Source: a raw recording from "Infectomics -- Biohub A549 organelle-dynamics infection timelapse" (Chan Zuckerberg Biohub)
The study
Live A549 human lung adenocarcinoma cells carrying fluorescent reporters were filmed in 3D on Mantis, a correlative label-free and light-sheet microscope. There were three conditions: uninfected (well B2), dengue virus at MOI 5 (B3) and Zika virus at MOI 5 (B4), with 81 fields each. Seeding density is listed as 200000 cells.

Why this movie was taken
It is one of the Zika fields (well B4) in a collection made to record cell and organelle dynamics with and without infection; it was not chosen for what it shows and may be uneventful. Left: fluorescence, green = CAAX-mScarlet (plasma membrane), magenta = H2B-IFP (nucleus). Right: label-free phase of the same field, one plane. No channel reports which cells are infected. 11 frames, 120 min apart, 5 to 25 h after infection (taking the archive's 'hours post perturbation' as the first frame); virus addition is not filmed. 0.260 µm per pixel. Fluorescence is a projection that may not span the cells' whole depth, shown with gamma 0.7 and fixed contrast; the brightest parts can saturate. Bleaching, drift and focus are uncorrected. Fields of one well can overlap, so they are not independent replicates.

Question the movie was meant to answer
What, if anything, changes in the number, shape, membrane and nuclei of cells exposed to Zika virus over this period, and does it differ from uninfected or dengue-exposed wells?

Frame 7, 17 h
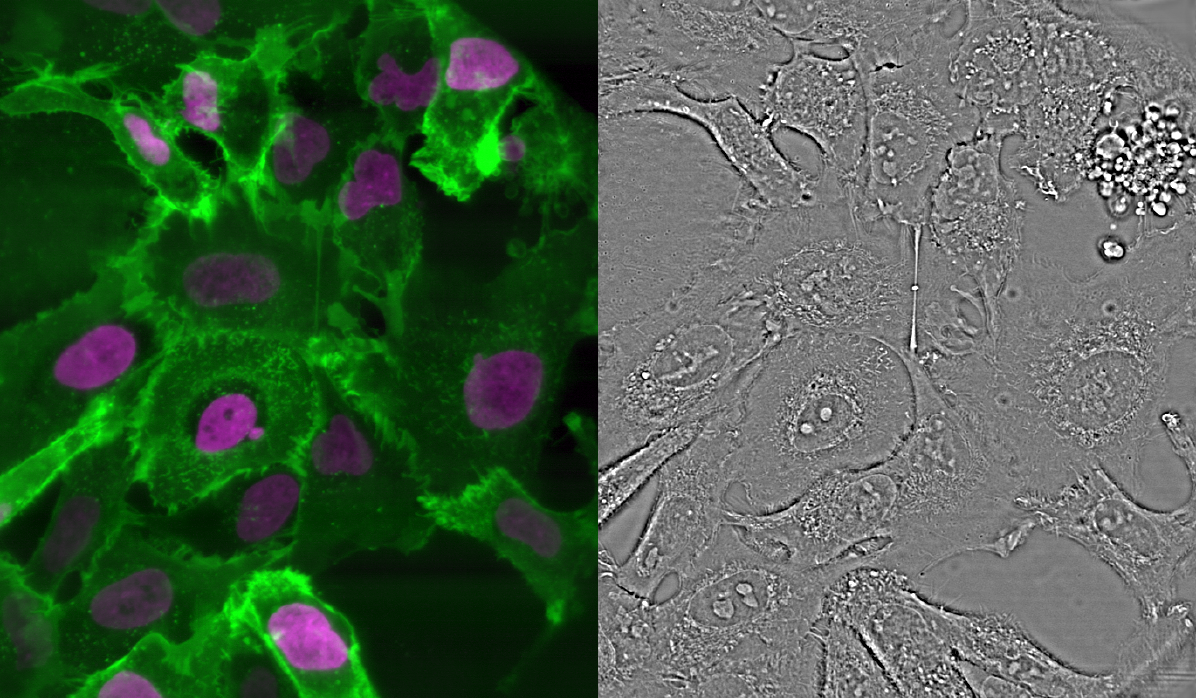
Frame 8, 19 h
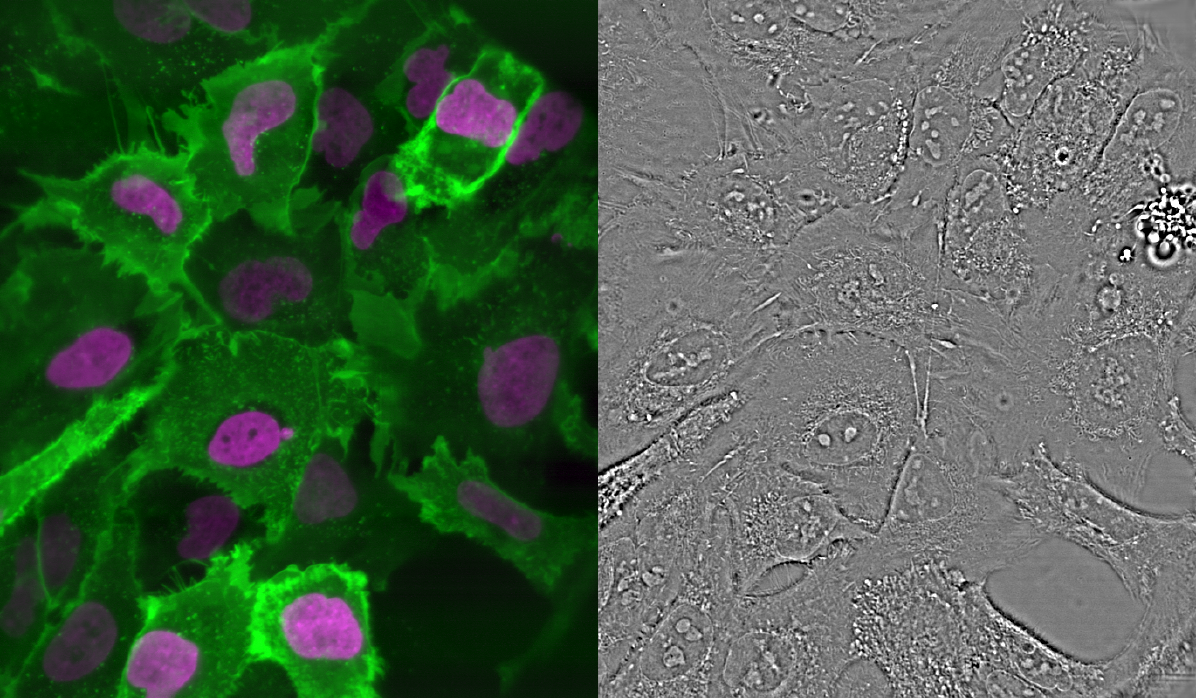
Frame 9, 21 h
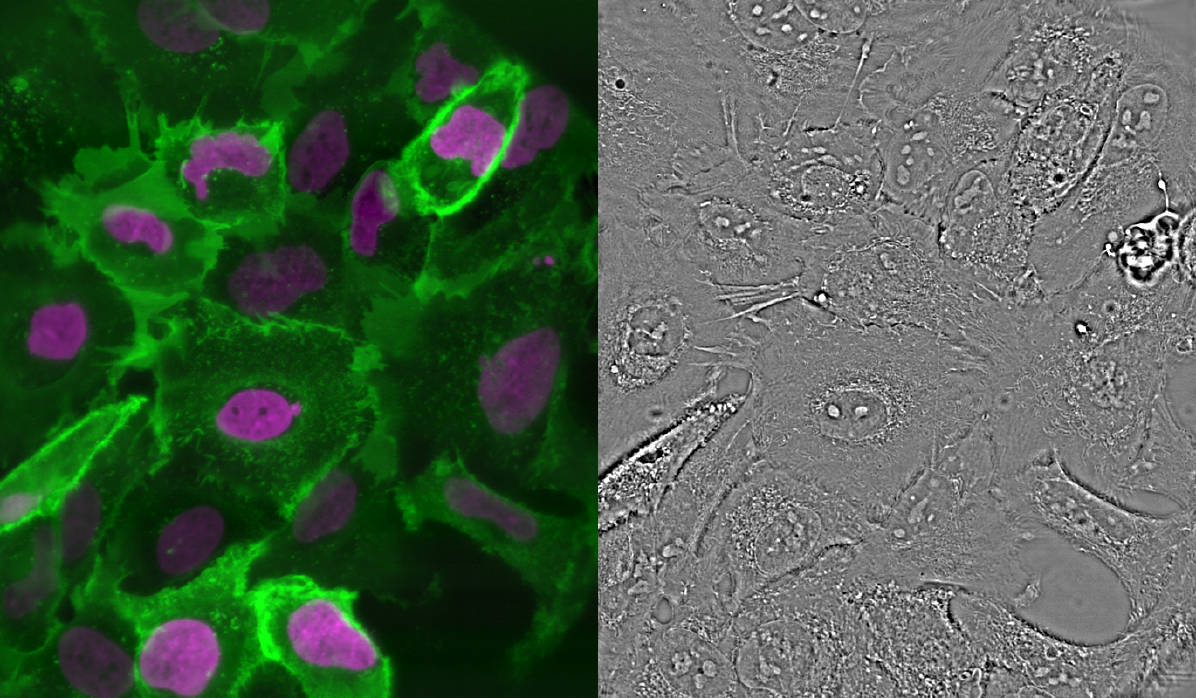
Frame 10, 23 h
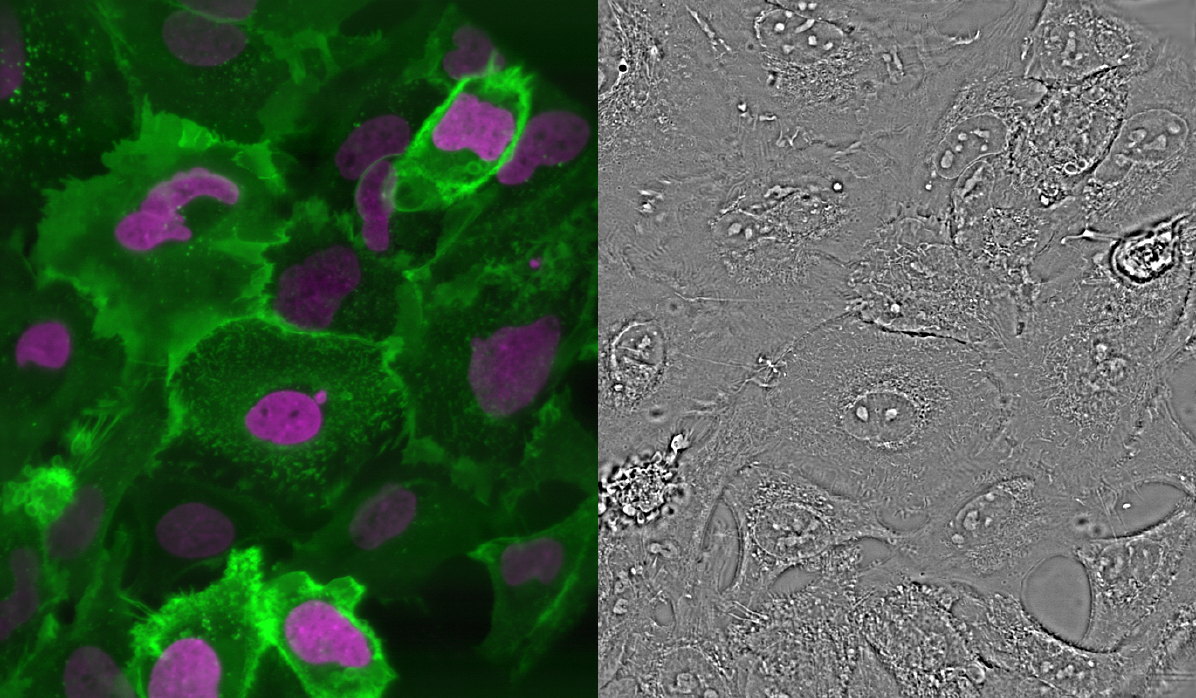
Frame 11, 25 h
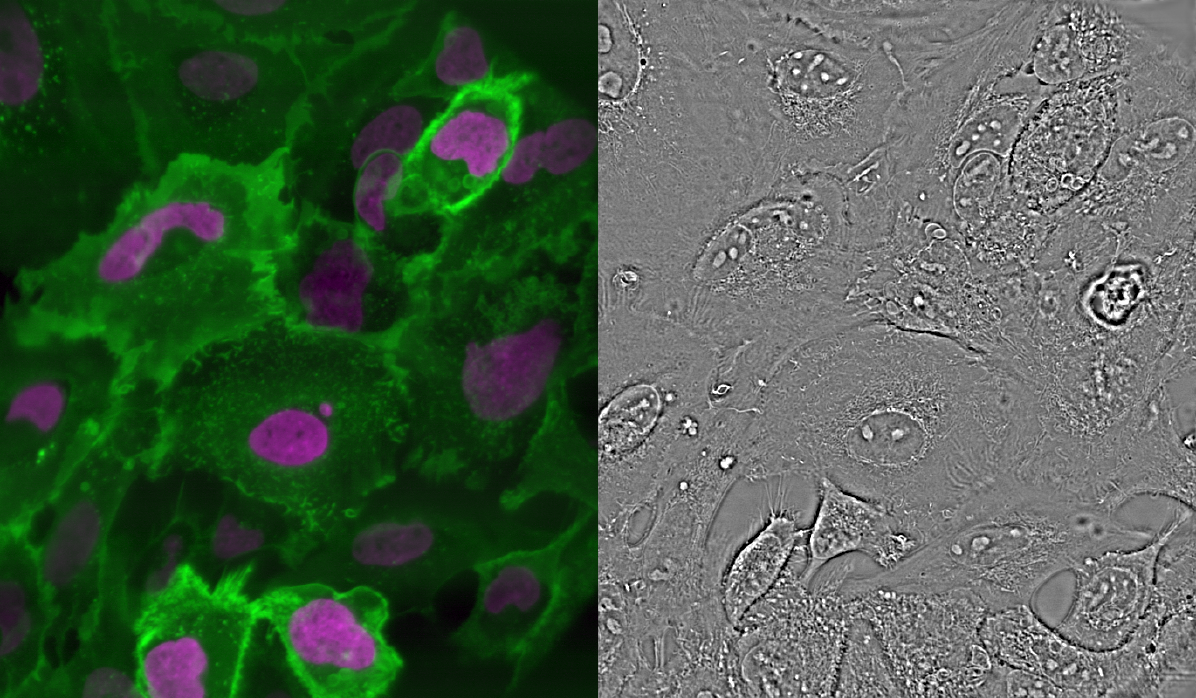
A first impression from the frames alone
Cytokinesis appears to reverse hours after two separate-looking daughters formed across a chromatin bridge. Seen: an H2B thread joins the two nuclei at 17 h. The daughters have separate CAAX borders at 19-21 h. At 23-25 h one lamella surrounds both nuclei. Knowledge: unresolved chromatin bridges can delay abscission and produce binucleate cells. Inference: a narrow intercellular bridge survived about 4-6 h of apparent separation, then widened until the bodies merged. Such late regression, after both daughters had respread, is more unusual than prompt furrow failure. Fusion or tight overlap remains possible, and nothing links it to Zika.

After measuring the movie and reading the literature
Two daughter cells appear to merge after dividing
In one of one sister pair followed here, two daughter cells that had been joined by a beaded DNA thread looked separate for two frames and then appeared as one cell with two nuclei, a known outcome of incomplete division that nothing here links to Zika virus.

What cannot be tested comes first. No z-stack, cytoplasmic tracer or finer timing is available, so continuity of the two cells, survival of a canal, and the bridge as cause are inferred. The claim covers one sister pair and one event.

A bright cell at the upper left has one nucleus at 15 h and has become two cells by 17 h; mitosis was not caught. A beaded H2B thread about 10 µm long lies between the nuclei at 17 h, several-fold above parallel lines but near background at one end. At 19 and 21 h the daughters have spread, their nuclei are about 35 and 29 µm apart, and membrane borders meet between them. At 23 and 25 h the nuclei abut inside one outline.

A projection could make two stacked cells look like one. Against that, 4 of 4 neighbouring pairs elsewhere show a clear CAAX line (2.3-7.2x), while here it falls to 1.9x and then 1.3x. The merged outline is no smaller than the two daughters together, and its CAAX is not brighter, whereas stacking should cost area and add brightness. Phase shows one organelle zone. Several results are less clean. A binucleate cell in the uninfected well itself reads 2.07x at one time and 1.1x at another, so the 23 h value is not decisive. Pair H2B sums move from 323k to 481k and then down to 344k. Area rises 41% between 21 and 23 h, from approximate hand-drawn outlines. I therefore put about 15% on overlap.

The best explanation, at about 70%, is the first reader's: abscission never finished and the canal reopened roughly 4-8 h after anaphase. Re-fusion of separated sisters remains possible. Of two bridged pairs seen, only this one merged; the dengue pair stayed separate, so a bridge alone does not predict the outcome.

This is established biology. In H2B-GFP mammary epithelial cells, bridge-induced regression gave binucleate cells 4.6-12.0 h after anaphase onset (PMC3343085), and chrysotile-treated cells regressed after 4-16 h (PMC4891019). Such lateness is therefore not new; what is left is one more example, in A549.

Nothing ties it to Zika: infection status is unknown, and 0 of 5 other movies, including two further Zika fields, showed a second case by eye. Zika is reported to raise mitotic errors in neural progenitors; a count over all 243 fields could ask that question, but this movie cannot answer it. The record mentions no such event and has no paper.

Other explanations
1. Tight overlap or stacking of two intact cells, about 15%. For: projection only; 23 h seam value 1.9x; some CAAX between the nuclei. Against: area and brightness, no crossing border, shared organelle zone.
2. Re-fusion of fully separated sisters, about 12%. For: no canal seen; chrysotile work reports daughters fusing after the bridge 'seemed to be resolved'. Against: it is the sister pair that merges, after a thread between them. Not separable from regression here.
3. Mistaken identity of a partner across a 2 h gap, about 3%. For: H2B sum jumps from 323k to 481k between 17 and 19 h. Against: no other nuclei of that brightness lie nearby.
4. As a reading of the 17 h bead only, about 15%: midbody H2B without DNA (PMC6021368). The thread towards both nuclei favours chromatin.
5. Zika as cause: untested and unsupported; 1 event, infection status unknown.
6. Drift, saturation, bleaching or splice as the source: not favoured; neighbours persist between frames and H2B is not saturated at 17-25 h.

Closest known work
Nearest: PMC3343085 (passages opened). H2B-GFP imaging of human mammary epithelial cells: persistent chromatin bridges caused furrow regression, with binucleation 4.6 to 12.0 h after anaphase onset (n = 3) and strings still present at 21.3 h. Same: H2B thread, hours of delay, binucleate end. Differs: telomere dysfunction or bleomycin, other cell type. Left as new: only that one A549 pair with a membrane marker, in a Zika-exposed well, shows the same sequence.
PMC4891019 (passages opened): about 20% of RPE-1 and LC-HK2 mitoses under chrysotile regressed after 4-16 h, some when the bridge 'seemed to be resolved'. Differs: fibres.
PMC5355243 (passages opened): bridge stage before regression 165 ± 111 and 354 ± 376 min under chrysotile.
PMC8699595 and PMC12217976, passages opened: bridge-linked regression as an established outcome, citing Steigemann 2009, which was not found or opened.
PMC6021368 (passages opened): H2B at midbodies without DNA.
PMC5180086 (passages opened): Zika raised abnormal mitoses in neural progenitors; no late regression in the passages read.

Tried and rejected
Overlap: tested by area and brightness, not favoured but not excluded. H2B conservation as proof of identity: does not hold well, so dropped; my earlier wording that the sum falls smoothly like an unrelated nucleus was too strong. The B2 binucleate cell as a clean seam-free control: dropped, because it reads 2.07x at 11 h and 1.1x at 23 h. Global CAAX threshold for outlines failed because neighbours are bright, so outlines were hand drawn. Search for other bridges in all six opened movies: one clear further case, without merging. Zika syncytia search gave only Zika envelope proteins fusing insect cells (PMC6071280, abstract). No frequency comparison between wells attempted.

